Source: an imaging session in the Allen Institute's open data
# Half the inhibitory neurons in upper visual cortex ramp up when a picture goes missing

A mouse watched eight new photographs flash past for an hour. It largely stopped working for water after fifteen minutes but kept running. The inhibitory neurons of its primary visual cortex went on following the pictures, and the spaces between them too. When a flash was left out, half of them tended to grow steadily more active until the next one came.

Such ramps are known from one class of inhibitory cell in mice viewing well-learned images, and new images are reported to largely remove them. Here the ramp was present within the first ten minutes. Over the hour it held its size at missing flashes and steepened in ordinary gaps, while the response to the pictures shrank by a third. It resembled a recovery from the last image, though the fixed rhythm leaves anticipation possible. Because all inhibitory classes were labelled together, the session also shows how the work is divided by depth. Cells near the surface favoured gaps and changes, and deeper cells followed the picture more consistently.

## The circuit and the experiment

Other work has established several main classes of cortical inhibitory neuron. Parvalbumin (PV) cells inhibit the cell bodies of excitatory neurons, and somatostatin (SST) cells inhibit their dendrites. VIP cells, common in upper layer 2/3, mainly inhibit SST cells and are inhibited by them in turn. Layer 1 has its own inhibitory cells, which act on the topmost dendrites, where feedback from other areas arrives.

In this five-month-old female mouse, inhibitory neurons of all classes carried the calcium indicator jGCaMP8s. The recording followed 602 cell bodies in eight planes, from 34 to 314 µm deep, about 9.5 times a second. Layers are inferred from depth. The cells' molecular classes are unknown, so every assignment to a class below is a guess.

An image appeared for 0.25 s, followed by 0.5 s of grey. It repeated at least nine times and then changed, and a prompt lick after a change earned water. There were 293 changes and 184 missing flashes. Five minutes of grey screen came before and after the task. In the training protocol this session introduces a new image set, and I take the images to have been unfamiliar.

The mouse earned water on only 14 of the 288 changes that required a lick. Even in the first fifteen minutes it caught just 10 of 34, not reliably more than its licking at repeats would predict. It ran for 93% of the hour, at about 14 cm/s on average. The results therefore describe an active animal that was not solving the task.

Activity is given as ΔF/F, fluorescence relative to baseline, and differences are in percentage points. The surrounding mesh of inhibitory axons and dendrites, the neuropil, also responded to each flash, reaching half its peak in about 50 ms. Some of that signal enters the cells' traces. Where it matters, I say what survives a deliberately harsh subtraction of this background, which erases the average flash response and also removes real activity that cells share.

## A missing flash divides the cells by depth

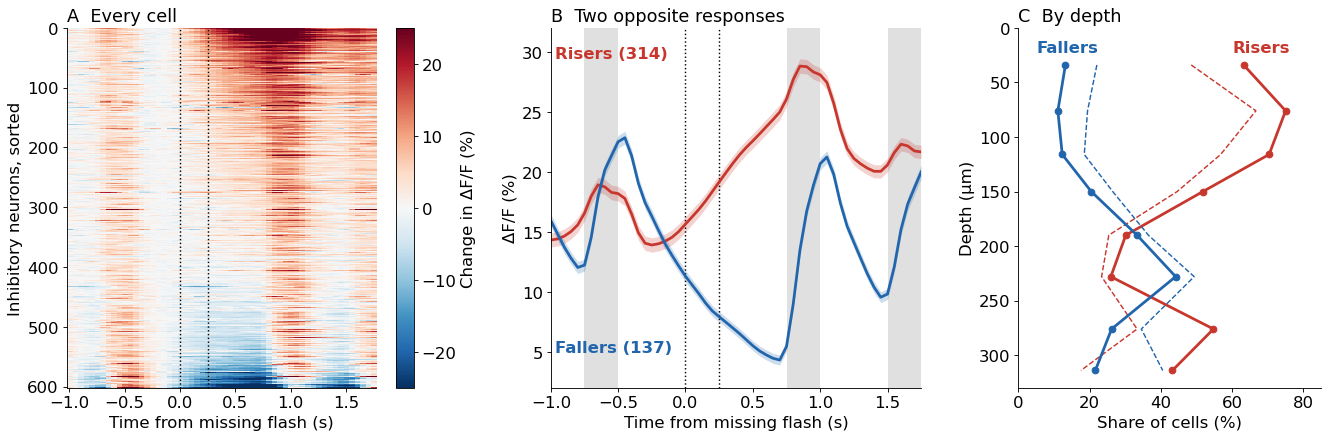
*Responses to a missing flash (dotted lines). Grey bars are real flashes. In A, cells are ordered on one half of the omissions and shown on the other. Dashed lines in C follow harsh background subtraction.*

During a missing flash, 314 cells (52%) became more active and 137 (23%) became less active. I call them risers and fallers, though they are two sides of a continuum. The median riser gained 7.5 points and the median faller lost 7.0. A cell's average response was highly repeatable (r = 0.97 across cells between alternate omissions). The typical riser went up on two omissions in three, and the group on 174 of the 184. The rise was similar whether the mouse slowed or sped up (9.0 and 9.8 points).

The balance reversed over about a tenth of a millimetre. At 34–116 µm, 70% of cells were risers and 12% were fallers. At 190–228 µm, 28% were risers and 39% were fallers. Harsh subtraction left 239 risers and preserved this reversal. Risers became common again in the two deepest planes (49%), but about half of these could not be separated from the background.

The likely cause is the layering of cell classes. VIP cells prefer weak stimuli, are suppressed by strong ones, and have contrast tuning complementary to that of SST cells (Millman et al., 2020, eLife). The fallers are probably image-driven SST and PV cells whose calcium drains away when their input stops. However, 63% of cells were risers even at 34 µm, in layer 1, where VIP cells are a minority. Ramping is therefore probably shared by other superficial inhibitory types.

## The climb begins before anything is missing

The risers turned upward about a quarter of a second before the flash was due, when nothing unusual had yet happened. They were already gaining 12 points per second as the due time passed. They continued at 12–15 points per second until the next image, with no jump at the moment of omission.

The same climb began in ordinary gaps, where the next flash cut it short. A cell's slope in those gaps predicted its response to a missing flash (rank correlation 0.78). This argues against surprise, but fits anticipation as well as recovery. More tellingly, a cell's behaviour on the long grey screens, with no rhythm to anticipate, predicted its response too (0.54 before the task and 0.52 after). On those two screens, 84% and 91% of fallers were dimmer than in the adjoining minutes of the task, while 68% and 59% of risers were brighter.

The simplest mechanism is release from inhibition. Each image would drive cells that hold the risers down, and the risers would recover once it ends. This agrees with electrical recordings in the same task, where firing in visual cortex ramps through an omission without interruption (Nitzan and Buzsáki, 2025, Science Advances). It also agrees with ramps found in naive mice under irregular timing (Huang et al., 2026, Science Advances).

Plain release may not be the whole account. A third or more of the risers were no brighter on prolonged grey, which suggests a passing rebound in those cells. And because the rhythm never varied, this session cannot exclude a timing signal learned earlier with other images.

## The image sets the level and the gap adds a ramp

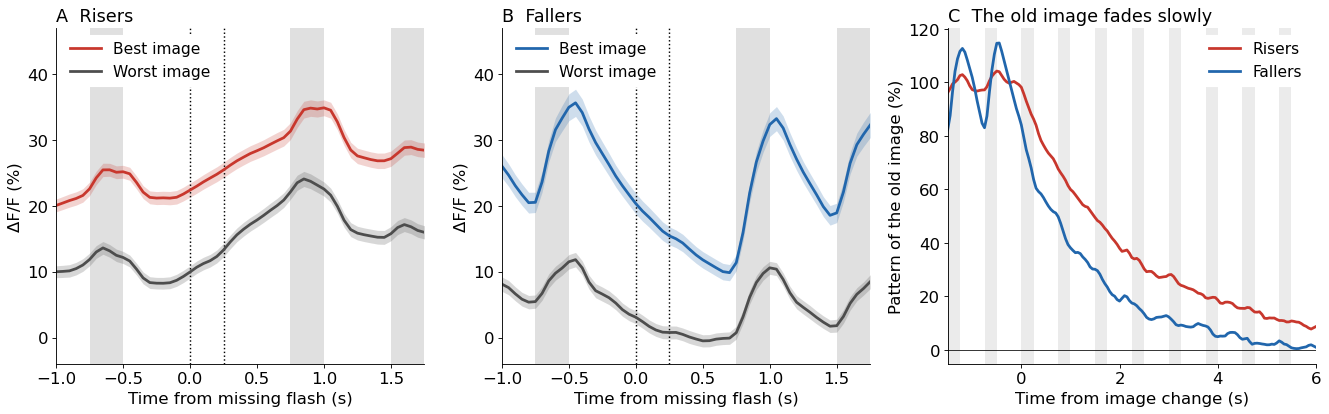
*A and B: missing flashes within runs of each cell's best and worst image, chosen from separate runs. C: how much of the previous image's activity pattern remains after a change.*

Nearly every cell cared which picture was showing. Of the 602, 585 distinguished among the eight images after allowing for running speed, and 578 did so after harsh subtraction. Preferences held between the two halves of the hour (median correlation 0.79). They were broad: on a sparseness scale from 0 for equal activity to all images to 1 for a single image, the median cell scored 0.12.

Together these mild preferences identified the image on 97% of held-out single flashes, against a chance level of 12.5%. Image identity explained a median 13% of a cell's variation between runs of flashes in the top three planes, and 29% in the bottom two. Superficial cells had equally large preferences but fluctuated more for other reasons. Any one plane identified the image on 86–95% of repeated flashes.

The risers carried two nearly separate signals. Just before a missing flash they stood at 21% ΔF/F during their best image and 9% during their worst. By the end of the gap they stood at 29% and 19%, having climbed almost in parallel. The starting level depended detectably on the image in 169 risers, but the size of the climb in at most a tenth of risers. After about a second of blank screen, their levels still identified the image on 79% of omissions, and their climbs alone on 45%.

VIP omission responses have been described as carrying no information about the missing image (Najafi et al., 2025, iScience). In these mixed classes the ramp carried some, and the level beneath it more. A plausible arrangement is that uneven input from local excitatory cells sets each level, while a common release from inhibition lifts the risers together.

The previous image also lingered after a change. Its pattern took roughly 1.5 s to halve in risers and 0.75 s in fallers. The new image registered at once: the step in activity at its first flash identified it 91% of the time. The lingering need not be a memory held in firing. Slow clearance of calcium from the cell bodies could produce both it and the image information during gaps.

## Layer 1 singles out a change that the mouse does not report

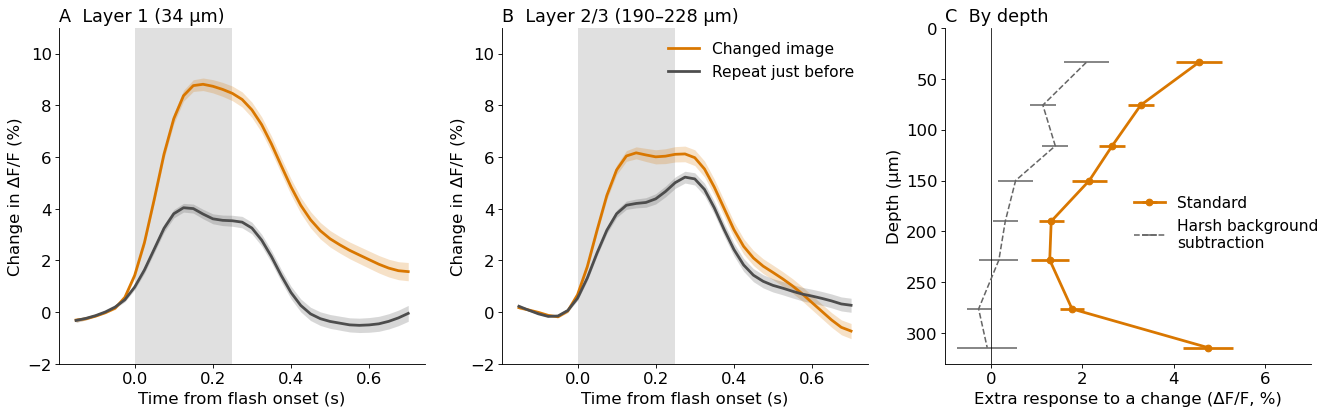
*Mean responses to a changed image and to the repeat just before it, and the difference between them at each depth.*

A change of image raised the mean flash response from 4.6 to 7.3 points. In all, 244 cells responded reliably more to a change and only six responded less. At 34 µm the response more than doubled, from 3.8 to 8.3 points, and 78% of cells showed the increase. At 190–228 µm it grew only from 4.9 to 6.2 points, and 19% of cells showed it.

Harsh subtraction left an extra 2.1 points in layer 1, reliable in a quarter of its cells, and about 0.3 or less at the middle depths. The deepest plane's increase (4.8 points) was as large as layer 1's. Harsh subtraction removed it during the flash but left 1.4 points just afterwards, so some deep cells may mark changes too.

Sensitivity to changes and to omissions were almost unrelated across cells (rank correlation 0.10), although both were common near the surface. The cells thus did not share a single signal for surprise. The average change response also showed no detectable dependence on which image had come before or on how long it had repeated.

The layer 1 increase was undiminished on the 226 changes with no lick nearby, and on changes where the mouse did not slow down. After the first fifteen minutes the mouse earned water on 4 of 254 changes, yet the population told a change from a repeat with 87% accuracy, against 50% by chance. Some of this information may have reached behaviour. After changes without a lick, the mouse slowed by 1.3 cm/s on average, against almost nothing after repeats, though a few images accounted for most of the slowing.

The probable source is excitatory input that has adapted to the repeated image and is fresh for the new one. Why layer 1 should show this so clearly is open. Its inhibitory cells are known, from auditory cortex, to give prolonged inhibition to distal dendrites and to change with experience (Abs et al., 2018, Neuron). My guess is that they receive strongly adapting feedback, and briefly limit dendritic input whenever the scene changes.

## The flash response wears down while the ramp takes hold

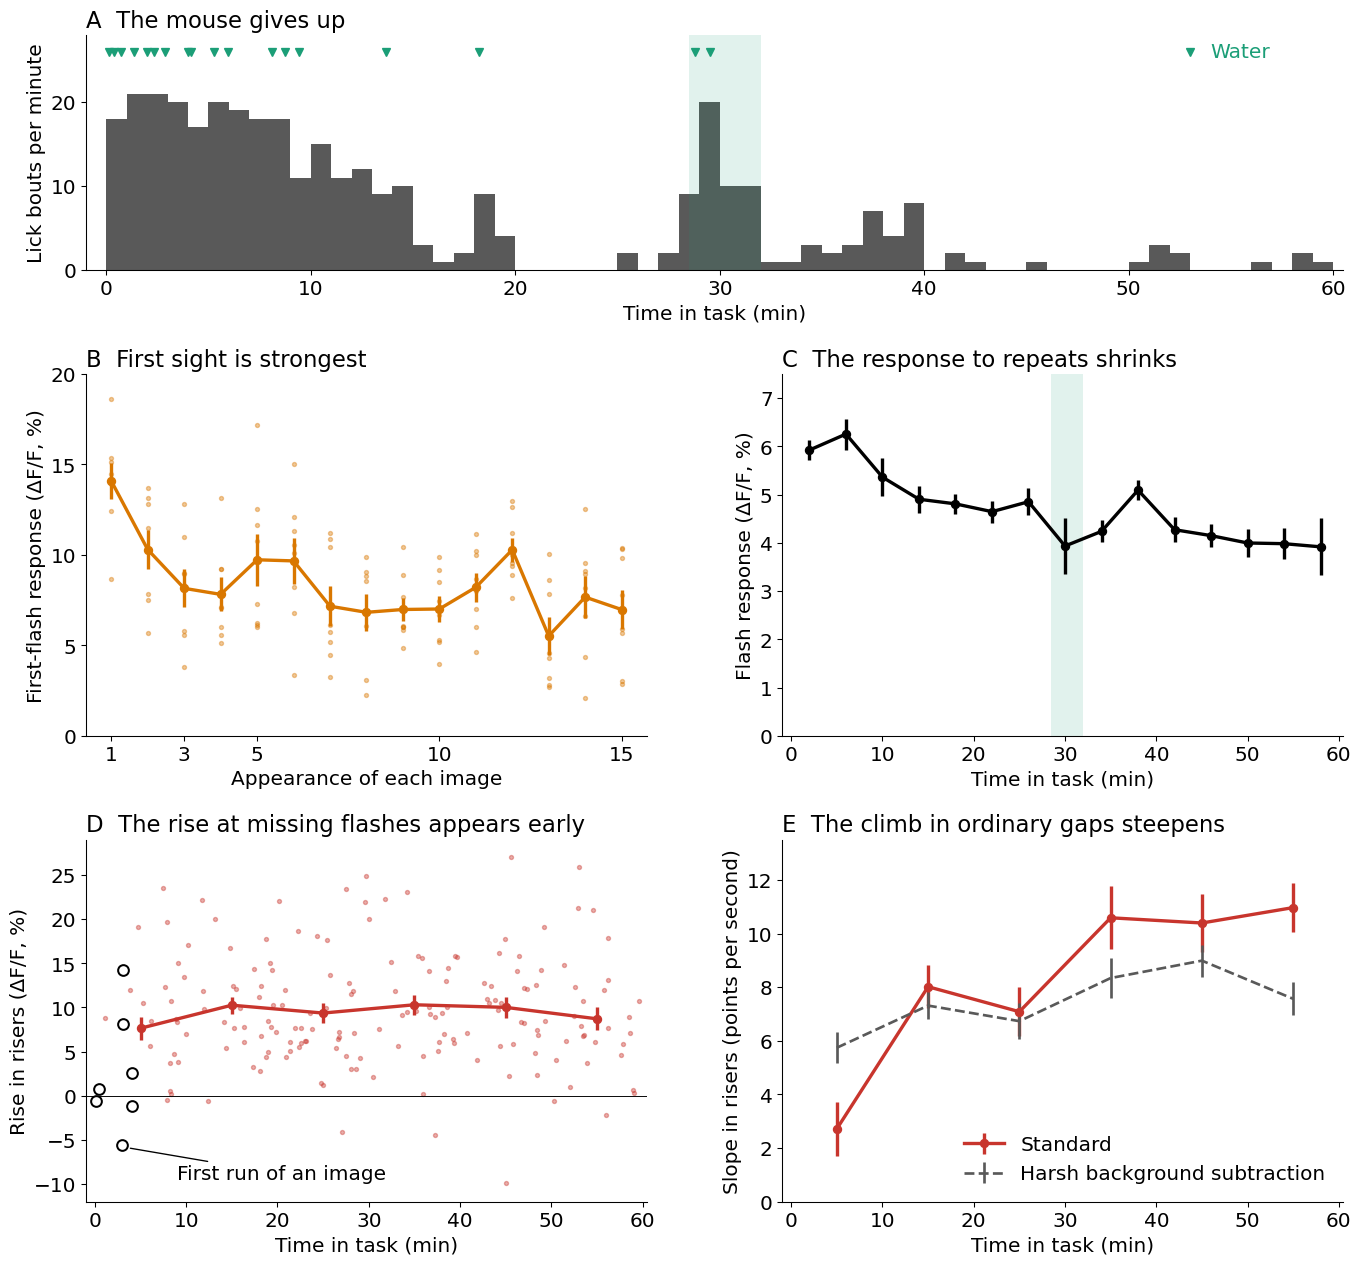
*Licking, flash responses and ramps over the hour. The green band marks a brief return to licking. Small dots are single images in B and single omissions in D.*

The first sight of each picture drew a population response of 14.1 points. When that picture next came round it drew 10.3, and on its third appearance 8.2. Five returns within the same opening minutes drew 9.8 points, which hints at novelty beyond the passage of time. But there were only eight first sights, six followed by water, and most of the signal was shared with the neuropil.

A slower decline followed. The response to repeated flashes fell from 5.9 points in the first ten minutes to 4.0 in the last ten, and it fell in 85% of cells. The loss was 24–40% at every depth, including the planes where focus drifted least. The neuropil declined in step, and harsh subtraction removed the effect. It is best read as a change in the inhibitory network as a whole, processes included.

Loss of interest in the task is an obvious rival. Around the thirtieth minute the mouse resumed licking, at 13 bouts a minute against 18 at the start. The flash response stayed low, at 3.9 points, or 4.7 away from the licks themselves. The decline also remained among flashes matched for running speed and free of licks. Pupil size was unavailable, so a slow change in arousal remains possible.

The risers' ramp did not follow this decline. Their mean rise at missing flashes was 7.6 points in the first ten minutes and between 8.7 and 10.3 in every later ten-minute period, with no reliable trend. Yet on the seven omissions within an image's very first run it was only 2.6 points, against 9.7 otherwise. Four of the seven closely followed water, so novelty and reward cannot be separated.

In ordinary gaps the climb steepened, from 2.7 points per second in the first ten minutes to 11 in the last, and similarly at matched running speed without licks. Harsh subtraction shrank this growth (5.7 to 7.6), so much of it was shared with the neuropil.

Garrett et al. (2020, eLife) found that VIP cells are driven by novel images, and that they ramp between flashes and during omissions when images are familiar. The shrinking flash response here, probably a habituation of excitatory drive, fits their picture, as does the steepening climb. A clear omission ramp within minutes fits less well. Novelty may wear off that quickly, other inhibitory classes may ramp regardless of it, or this more sensitive indicator may reveal weaker ramps. One constantly running animal cannot decide among these.

## Risers and fallers share a fluctuation with the neuropil

If mutual inhibition dominated, a chance increase in risers should accompany a decrease in fallers. Apart from their average stimulus responses, they tended to move together. The mean correlation between a riser and a faller was +0.13, close to that among risers (+0.19) and among fallers (+0.15). One shared fluctuation accounted for 19% of this variation and moved 96% of the cells in the same direction. Running speed explained only 4% of that fluctuation. It closely tracked the neuropil (r = 0.91), and harsh subtraction reduced the riser–faller correlation to +0.03.

Six cells opposed the risers in both halves of the hour (median correlation −0.19). All were among the steepest fallers, with flash responses about twice those of other fallers, which makes them candidates for SST cells competing with VIP cells. But the count depended on the background: none qualified without any subtraction, and 69 did after the harsh one. Common input, perhaps related to arousal, or stray neuropil light could therefore hide wider competition.

## Before a lick, the mouse stops and the network dims

The mouse braked before it licked. Across 217 unrewarded lick bouts away from image changes, its speed fell from about 12 to 1 cm/s over the final second. The inhibitory population dimmed along with the braking and was 4.8 points down just after the first lick. The neuropil dipped as much, and harsh subtraction left only about 1 point. Stops without a lick gave a dip less than half as deep, so loss of the drive that accompanies locomotion is probably only part of the cause.

In the last 0.4 s before a lick, 123 cells brightened sharply, which looks like preparation to act. It is probably movement of the brain. The focal plane drifted by 7–13 µm over the session, and cells that brightened with that drift tended to be those that brightened before licks (rank correlation 0.54). Responses to omissions and changes had no such relation to drift (0.03 and −0.07). This session gives no good evidence of a decision signal in these cells.

## What this suggests about the circuit

In this mouse, activity shifted between inhibitory cells with each flash. Image-driven cells, most common in the middle of layer 2/3, were active with the picture, and superficial cells gained ground as the screen stayed blank. That need not mean more inhibition of excitatory cells, since VIP risers would relieve it. Layer 1 added a brief response when the picture changed. All of this continued with almost no rewards. My interpretation is that much of what looks like expectation in this circuit arises from suppression, recovery and adaptation. Varying the length of the gaps, in cells of known molecular class, would test that directly.

